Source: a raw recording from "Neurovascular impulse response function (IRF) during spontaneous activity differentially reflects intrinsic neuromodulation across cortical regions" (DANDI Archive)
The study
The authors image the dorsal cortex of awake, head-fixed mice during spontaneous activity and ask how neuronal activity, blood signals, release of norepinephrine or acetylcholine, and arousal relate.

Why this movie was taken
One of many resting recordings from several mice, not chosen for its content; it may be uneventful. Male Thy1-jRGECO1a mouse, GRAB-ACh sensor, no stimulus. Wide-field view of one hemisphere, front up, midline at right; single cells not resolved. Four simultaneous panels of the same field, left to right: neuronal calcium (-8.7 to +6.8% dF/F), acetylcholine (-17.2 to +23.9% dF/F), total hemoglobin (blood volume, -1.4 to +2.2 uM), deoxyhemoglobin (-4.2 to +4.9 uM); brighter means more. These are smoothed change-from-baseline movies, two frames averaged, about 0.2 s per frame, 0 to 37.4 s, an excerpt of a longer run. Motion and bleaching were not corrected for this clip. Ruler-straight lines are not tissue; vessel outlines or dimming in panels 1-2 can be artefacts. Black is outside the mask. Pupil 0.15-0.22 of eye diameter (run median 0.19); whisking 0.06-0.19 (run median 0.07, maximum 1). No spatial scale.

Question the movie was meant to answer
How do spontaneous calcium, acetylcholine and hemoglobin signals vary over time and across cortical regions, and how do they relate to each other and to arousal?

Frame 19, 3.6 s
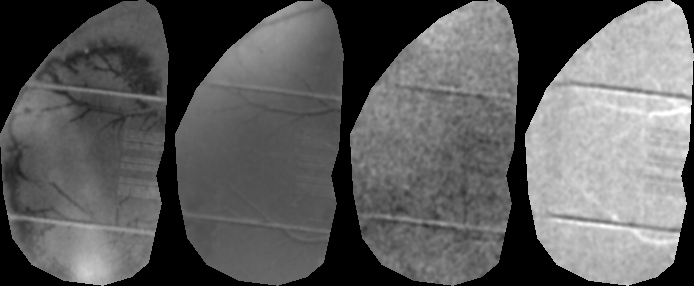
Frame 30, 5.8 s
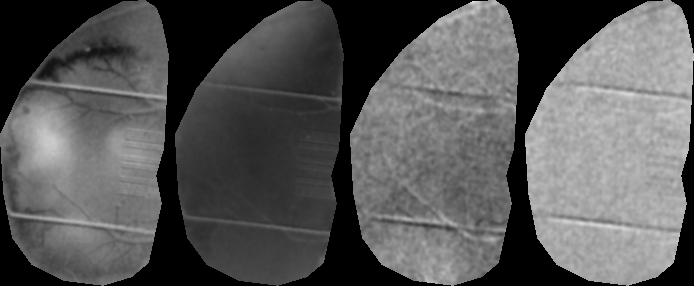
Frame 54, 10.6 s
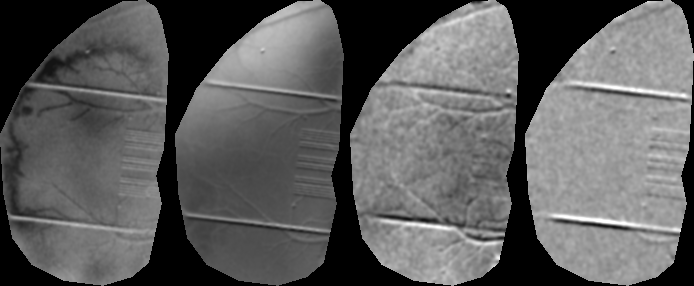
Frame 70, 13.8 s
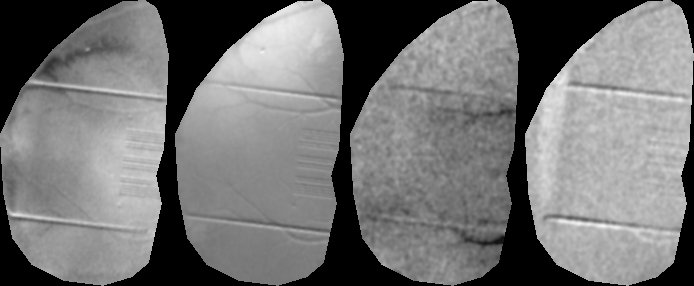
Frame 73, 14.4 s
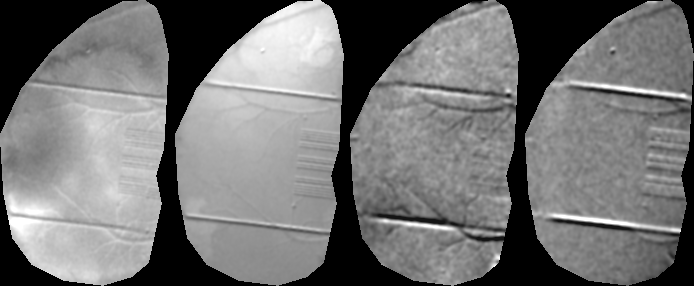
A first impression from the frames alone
Vessel-shaped calcium contrast reverses sign and appears to follow local calcium rather than hemoglobin. Seen: the branches are much darker than their surroundings at 3.2-4.2, 18.0, 23.4 and 34.0 s, almost invisible at intermediate times, and the frontal arc is brighter than its surroundings at 30.8, 33.0 and 36.8 s. At 21.2 s the medial part of the arc is dark while its lateral part is not. Neither hemoglobin panel shows the arc. At 36.8 s it is bright as deoxyhemoglobin rises. Simple absorption would be expected to track blood, and would hardly give opposite contrast along one arc. Inference: the change may be scaled up over vessels, for example through a low or wrongly offset fluorescence baseline or over-correction; less likely, there is a perivascular calcium signal. Either way, some extreme calcium values lie on vessels and could bias frontal averages.

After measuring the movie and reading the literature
Vessel-like branches exaggerate the nearby calcium signal
In both clips of one mouse, and weakly in one of three other mice, pixels on a vessel-like frontal arc show the same calcium changes as the brain beside them but larger, about one and a half times in the main clip, most likely an artefact of how relative brightness is computed, although the cause could not be tested.

What is missing comes first: without raw counts or a baseline image, the cause could not be tested, and the branches are called vessel-like only from their shape.

In this resting mouse, a feathery frontal arc and a lateral tree are darker than nearby cortex in calcium when the cortex is quiet and brighter when it is active. Using branches chosen in a second clip of the same animal, contrast is negative in 83 of 83 lateral-arc frames with neighbouring calcium below -2.5%, and positive in 10 of 10 above +1.5% (medial arc 99% of 99, and 8 of 8). The bright side rests on few, mostly late frames. Medial-arc contrast goes from +0.9 to -1.8% within 0.6 s.

Contrast follows neighbouring calcium (r 0.86, 0.95, and 0.84 in the lateral tree); gains are 1.53, 1.44 and 1.33. Calcium predicts held-out contrast better than hemoglobin (0.72/0.90/0.69 v 0.38/0.58/0.53), and slopes exceed every one of 200 shifted masks. ACh and hemoglobin panels have no raised arc gain. Motion proxies, clipping and ring distance do not remove it. Against generality, only 3 of 5 segments behave so: two medial trees follow hemoglobin and global calcium as well. The split at 21.2 s is small.

Gain repeats in the second clip (arc 1.34, 1.29), and weakly in another single-hemisphere mouse (1.35, then 1.13 in its other half), whose remaining vessels fit hemoglobin better. In three clips of two further mice vessel gain is 0.99-1.04. So 2 of 4 mice show it at all.

My inference, about 75%, is a scale-factor artefact of normalised fluorescence: too large an offset subtracted, or less calcium-insensitive light over absorbing branches. A strictly constant factor does not fit fully: slopes fall to 0.18, 0.18 and 0.02 above baseline, fast slopes vary with calcium level, and contrast crosses zero slightly below zero. Gain persists in the fastest band, but heartbeat aliasing weakens this as evidence against blood. A perivascular calcium signal remains possible at about 5%.

Frontal averages are modestly affected: SD falls from 2.05 to 1.86% without branches, with almost the same time course.

The study's article was not found. The nearest paper opened, PMC5003860, already explains why dark signal must be removed before pixel brightness cancels. What remains is one documented example, useful for quality control and not new biology.

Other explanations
Hemoglobin absorption or a wrong hemoglobin correction: about 9% for the arc and lateral tree. For: contrast correlates with HbR (-0.62, -0.62, -0.70), and hemoglobin alone reaches CV R2 0.38-0.58; it does as well as calcium in both medial trees. Against: no arc in the hemoglobin panels, and calcium predicts better. HbR also correlates with ring calcium (about -0.6), so the two are confounded. The fast-band argument is weak: heartbeat may be aliased at the 10 Hz recording rate.

True perivascular or locally stronger calcium: about 6%. For: it would be local and reverse sign. Against: branch traces copy neighbours (r 0.91-1.00 by band), lag peak at 0, and vessels in two other mice have gain about 1.

Uneven depth sampling or sensor expression under the branches: about 5%; not testable here.

Motion or focus: about 4%. For: proxies explain 38-49% of arc and lateral-tree contrast. Against: calcium slopes with them included remain 0.50, 0.42, 0.30.

Display, clipping or smoothing: about 1%; frames with little clipping give 0.56, 0.44, 0.34.

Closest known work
Nearest: PMC5003860 (opened), a wide-field mapping methods paper. Same: it states that dark signal must be subtracted before dF/F or fixed pixel brightness differences do not cancel, especially at low counts. Different: in the passages read its vessel artefacts come from hemoglobin absorption; no vessel-shaped calcium gain. What is left as new is only a documented instance: branch-shaped, sign-reversing gain in particular clips of this dataset.

PMC2612132 (opened): voltage-dye dF/F is biased because non-functional staining adds to F, not dF. Same principle; no vessels in the passages read.

PMC12119086 (opened): vessel dilation occludes GFP, sometimes vessel-shaped. Different: driven by blood.

PMC11177117 (opened): related system; says some brightness variations do not affect normalised changes apart from noise.

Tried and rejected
NOT RUN: raw or uncorrected fluorescence, baseline intensity, calcium-insensitive fluorophore (data absent); sign-reversal counts in other clips.

Hemoglobin with four terms: weaker than calcium for arc and lateral tree, equal for two medial trees. Shifted masks: below observed in all cases. Motion, drift, ACh, clipping, distant ring (gains 1.54, 1.73, 1.37): none removes it for arc and lateral tree; the anterior medial tree falls to slope 0.05 with all terms. Global instead of local calcium: coefficient about 0 for arc and lateral tree, but 0.30 and 0.35 with local about 0 in the medial trees. The claim that the whole vessel tree behaves alike was dropped.

PROCESSING: the clip averages two frames, smooths 1 px (1.5 px in hemoglobin panels) and clips to 8 bits. Averaging and smoothing are linear and tend to shrink fine contrast; they should not create a gain. The extra hemoglobin smoothing could hide thin branches, though other vessels remain visible. Excerpting can shift the zero crossing, since the baseline was set outside this clip. The authors' normalisation, done before this clip, could produce the effect and is the leading suspect.

BIAS: leaving branches out changes SD of the frontal average from 2.05 to 1.86 (r 0.9988); branches are 11% of usable area and hold 37% of floor-clipped pixels.

